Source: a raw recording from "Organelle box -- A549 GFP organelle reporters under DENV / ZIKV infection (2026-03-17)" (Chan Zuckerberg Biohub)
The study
Live A549 human lung adenocarcinoma cells, each well carrying one GFP-tagged marker (NPM1, H2BC21, ACTB, SLC3A2 or G3BP1), were imaged in 3D every 6 h on a spinning-disk confocal, in two uninfected wells, a dengue-infected well and a Zika-infected well.

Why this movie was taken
It is one of 9 fields from dengue well C5 with the G3BP1 marker, part of a systematic collection and not chosen for its content; it may be uneventful. Left: GFP-tagged G3BP1, a marker for stress granules, as the archive's maximum projection, which may not span the whole cell depth (gamma 0.7, fixed contrast; the brightest parts can saturate). Right: label-free phase, one plane, reconstructed from brightfield. 0.353 µm per pixel. Five frames, at 0, 6, 12, 18 and 24 h after the first; filming began a few hours after virus was added, exact delay and dose not given. No channel shows which cells are infected. Cells can move, divide or detach unseen between frames. Bleaching, drift and focus are uncorrected. Fields of one well may overlap and are not independent replicates. Uninfected and Zika fields are available for comparison.

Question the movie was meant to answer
Does the distribution or brightness of G3BP1, or the cells' number and shape, change over 24 h in a dengue-exposed well, and if so in which cells and when?

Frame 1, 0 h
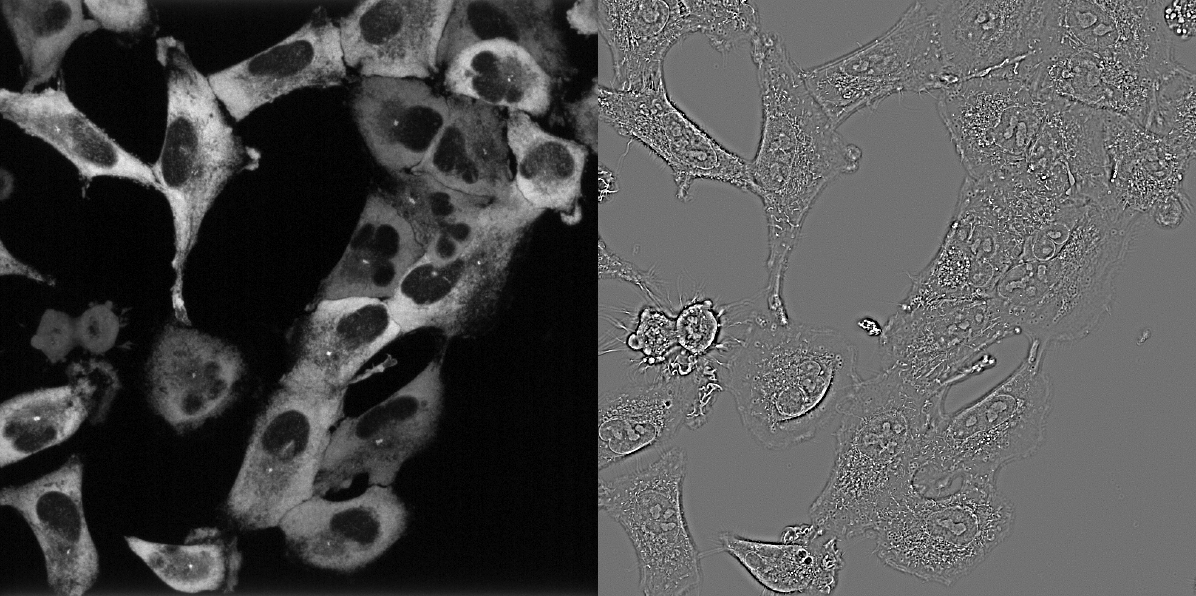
A549 lung epithelial cells carry GFP-tagged G3BP1, an RNA-binding protein that normally stays dispersed in the cytoplasm. In other work, when stress stalls translation, often through eIF2α phosphorylation, released mRNA lets G3BP1 condense into stress granules, which dissolve when translation resumes. Dengue replicates its RNA on ER membranes, and the double-stranded intermediates can trigger PKR. Yet flaviviruses often suppress granule assembly, and dengue's noncoding RNA can bind G3BP1, so infection need not produce granules. The experiment asks whether G3BP1 condenses, changes in amount or stays diffuse as infection proceeds, and whether the cells survive.

At this point most cells look unstressed by this marker: G3BP1 fills the cytoplasm and is largely excluded from the nuclei. Several cells hold one or a few tiny bright foci, often beside or over the nucleus, unlike the many scattered granules of a strong stress response; their identity is unknown. G3BP1 level differs between neighbours, probably through expression or cell thickness. Most cells are spread, some joined in a loose sheet and others elongated, and several have lobed or multiple nuclei. A rounded, dim pair with fine retraction fibres could be finishing division or detaching and dying. Nothing here identifies infected cells.

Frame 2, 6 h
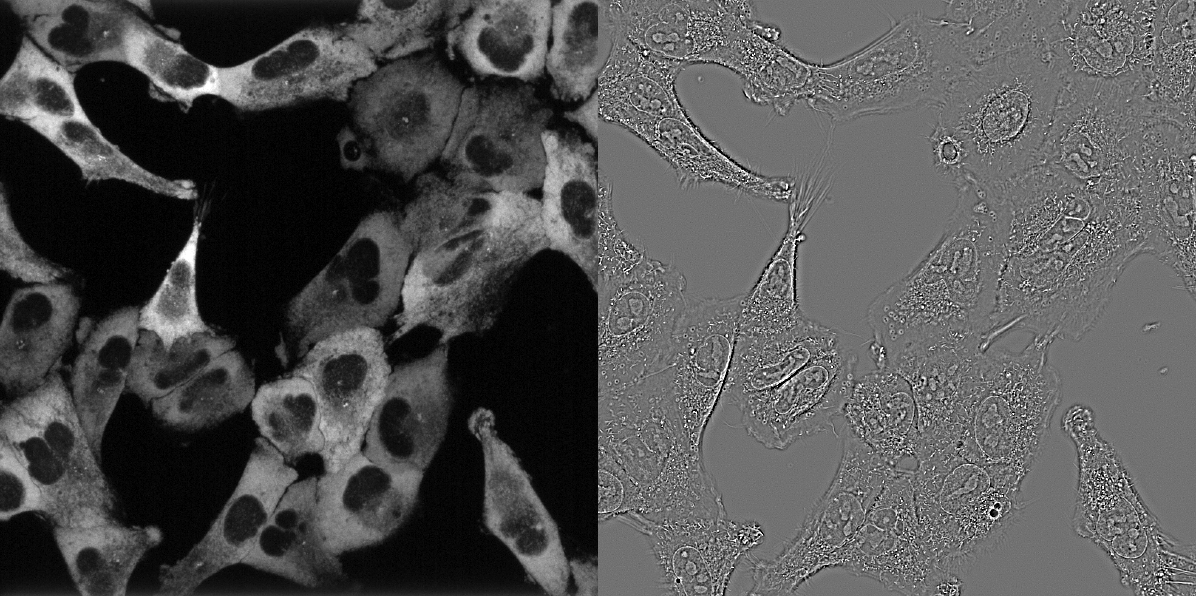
The cells spend this interval moving and respreading rather than mounting a visible stress response: G3BP1 stays diffuse in the cytoplasm, with no burst of granules. The cell with a three-lobed nucleus, recognisable in both frames, keeps one small focus beside its nucleus. Such a persistent single perinuclear focus probably reflects a stable local structure, perhaps near the centrosome, rather than translation arrest.

One brightly labelled cell tapers to fine retraction fibres, as if it has pulled its rear free. It may be the long-tailed cell from 0 h, relocated along its process. Beneath it, two dim cells with parallel, elongated nuclei share a straight border, probably recent daughters of the isolated cell there. The rounded pair is gone and spread cells occupy its area, which favours division over death, though unseen detachment and replacement remain possible. A small G3BP1-containing body beside one round cell could be a fragment. Absence of granules does not show absence of infection.

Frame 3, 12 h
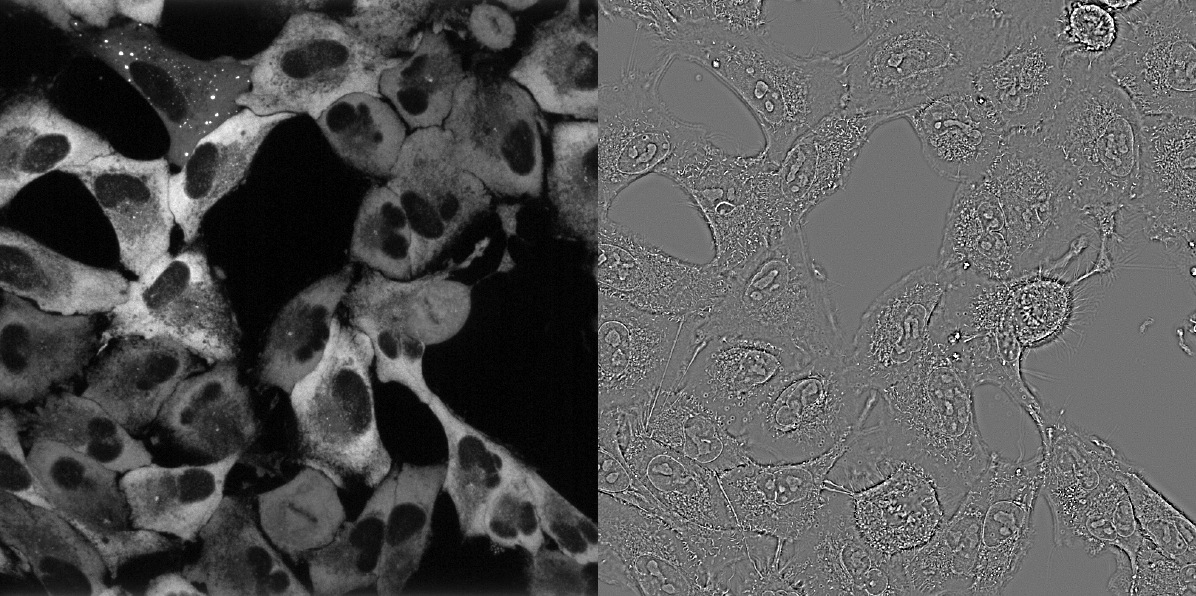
One cell now has what look like G3BP1 stress granules: dozens of bright foci of mixed size scattered through its cytoplasm on both sides of the nucleus, unlike the one or few specks seen earlier. This pattern would fit stalled translation releasing mRNA onto which G3BP1 condenses. PKR sensing dengue RNA is one possible trigger, but a single cell is weak evidence for it, because one equally granular, equally dim cell appears at the same time in an uninfected well. Spontaneous stress, or an aggregate-like state of the tagged protein, would explain both. The cell stays flat and attached with an intact nucleus, so it is not visibly dying. Its diffuse G3BP1 is only about a third as bright as its neighbours', through recruitment into foci or low expression. I cannot trace it back to 6 h. Touching neighbours remain diffuse, so the response is confined to this cell.

Elsewhere the population is growing. Three rounded cells have G3BP1 throughout except for a narrow central bar, probably the metaphase chromosome plate, clearest in one; another of them still holds retraction fibres to the substrate. The tapered bright cell has probably respread, and the gaps between cells have narrowed.

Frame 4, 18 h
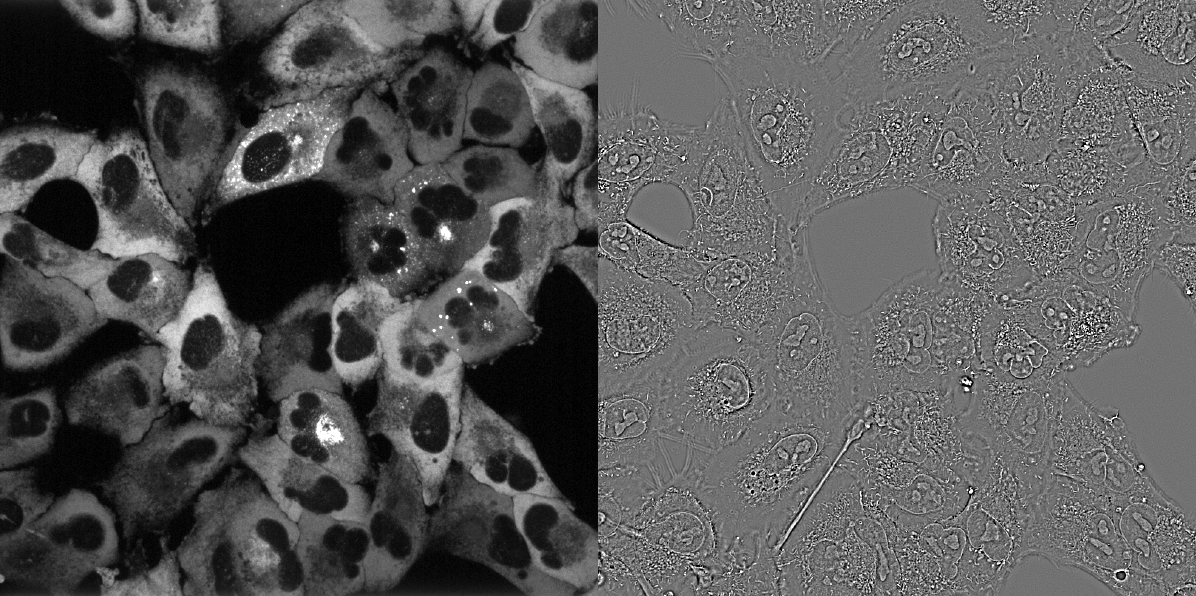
G3BP1 condensation now appears in about five cells, most around the central gap, with fainter juxtanuclear gatherings in two more. It has not simply widened from the first cell: a dim, diffuse cell lies where the 12 h granular cell lay and is probably that cell with its foci dissolved, though replacement is possible. In Huh7 cells dengue has been reported to induce only a few sporadic, oscillating granules, or none [PMC5225315].

Two touching cells with lobed nuclei, probably the diffuse pair in the same place at 12 h, now hold scattered granules plus a dense mass beside the nucleus. A neighbour has larger, rounder foci, a brighter cell many fine specks, and a cell farther down one large patch nestled among its nuclear lobes.

The scattered foci fit stress granules, or the smaller bodies that form in A549 cells when double-stranded RNA activates RNase L [PMC7008361]; G3BP1 alone cannot separate them. The juxtanuclear masses could be G3BP1 at the perinuclear compartments where flaviviruses concentrate replication [PMC10754076], or an aggresome-like deposit.

Such clusters are absent from the uninfected fields examined at this time and present in another field of this well, so delayed, patchy onset fits progressing infection, though no marker confirms it. Affected cells remain flat and attached, no rounded mitotic-looking cell is left, and the sheet is denser.

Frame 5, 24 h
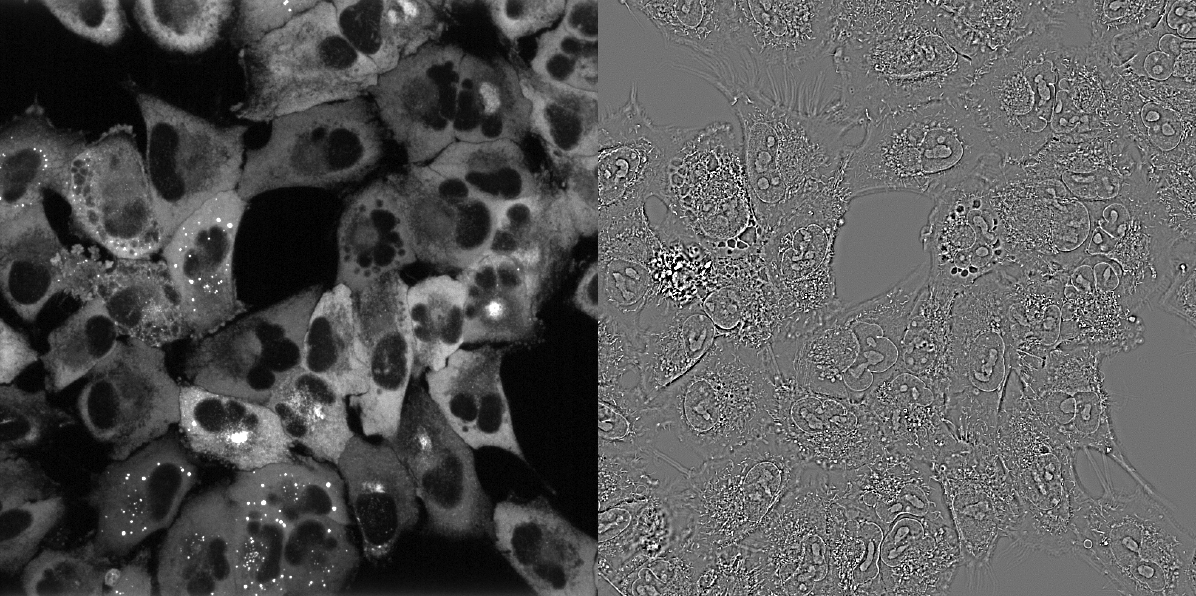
G3BP1 condensation now reaches about fourteen cells, and the first clear cell damage has appeared. Scattered round foci resembling stress granules fill a cell beside the central gap, one farther along the same side and several lower down, including a large multinucleate one. Others hold mainly a juxtanuclear mass. The two patterns may interconvert: a cell with scattered foci at 18 h is probably the one that now has a single compact mass, and the large multinucleate cell with scattered foci lies where a cell held a diffuse central mass. Where the granular pair lay, lobed-nucleus cells are now diffuse; if these are the same cells, their condensates dissolved.

On the opposite side of the gap, two neighbours are packed with vacuoles that exclude G3BP1, and a blebbed, clumped mass beside them looks like a dying cell or its debris. Both vacuolated cells also carry fine foci, but one of the lobed-nucleus cells has round inclusions and no foci, so the changes need not coincide. Flaviviruses can swell ER-derived vacuoles, which would fit late infection. Uninfected fields show neither multi-cell condensation nor vacuole-packed cells at this time, whereas another field of this well and a Zika field show both, so exposure to virus is the likely cause, though infection of these cells is not shown. Most cells stay attached and many diffuse, and the sheet no longer gains area.

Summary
G3BP1 is a cytoplasmic RNA-binding protein that condenses when stress releases mRNA from stalled ribosomes. At 0 and 6 h it stayed diffuse in these A549 cells apart from isolated tiny foci, which uninfected cells also carry, while the cells moved, respread and probably divided. At 12 h one cell held dozens of bright foci, although its touching neighbours stayed diffuse; elsewhere three rounded cells showed probable metaphase plates. By 18 h about five cells had clear condensates, and by 24 h about fourteen, as scattered granules, dense juxtanuclear masses or both. Some cells near earlier granular cells were diffuse later, so condensates may dissolve, but 6 h gaps prevent secure tracking. The sheet spread from about half to three quarters of the field by 18 h, then stopped gaining area as vacuolated cells and a blebbed, probably dying mass appeared. Delayed, cell-by-cell onset fits dengue RNA accumulating and activating PKR or RNase L, but neither was measured. In Huh7 cells dengue activates PKR without phosphorylating eIF2α and suppresses stress granules [PMC5225315], so these condensates need not be classical ones.

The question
The movie answers largely yes for distribution. G3BP1 is almost entirely diffuse at 0 and 6 h, condensed in one cell at 12 h, and in growing minorities at 18 and 24 h, in several parts of the sheet. Three uninfected fields from two wells showed no such rise: one granular cell at 12 h, none at 18 or 24 h. A second dengue field of the same well rose similarly and a Zika field earlier and more strongly. The 18 and 24 h change is therefore associated with the virus-exposed wells, while the single 12 h cell is within what uninfected wells show. There is no uniform brightness change: typical cellular G3BP1 signal stays within about 10%, although bleaching, focus and saturation limit this. Cell coverage rises through probable division, migration or both, in uninfected fields too. Most cells stay flat and attached; vacuolation and a probable death appear at 24 h. The movie cannot show which cells are infected, and one dengue well gives no independent replicate.

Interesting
1. G3BP1 forms two patterns, scattered round granules and a juxtanuclear mass (18 and 24 h), and probably switches between them in some cells. The masses, unlike the tiny single foci of uninfected cells, could be replication-associated membranes, aggresomes or merged granules. The difference is clear, its meaning uncertain. Co-staining for poly(A) RNA, eIF3, dengue NS3, double-stranded RNA and vimentin, with PKR or RNase L knockout, would separate these.

2. Many condensate-bearing cells have lobed or multiple nuclei, and several masses sit among the lobes. Polyploid cells might respond more readily, or a perinuclear compartment might deform the nucleus. Confidence is low, because such nuclei are common from 0 h and in uninfected fields, and several affected cells have plain oval nuclei. Scoring nuclear shape against foci in all wells, with faster imaging, would test association and order.

3. At 24 h large vacuoles excluding G3BP1 occur with fine foci in two cells, while round inclusions occur without foci in another. Vacuole-packed cells also appear at 24 h in another dengue field and a Zika field, but not in the uninfected fields. Vacuolation may be a separate or later response, perhaps ER swelling or macropinocytosis. Confidence is moderate that they can be uncoupled, low on mechanism. ER, lysosome and dextran labels with a viral reporter and death dye would tell.

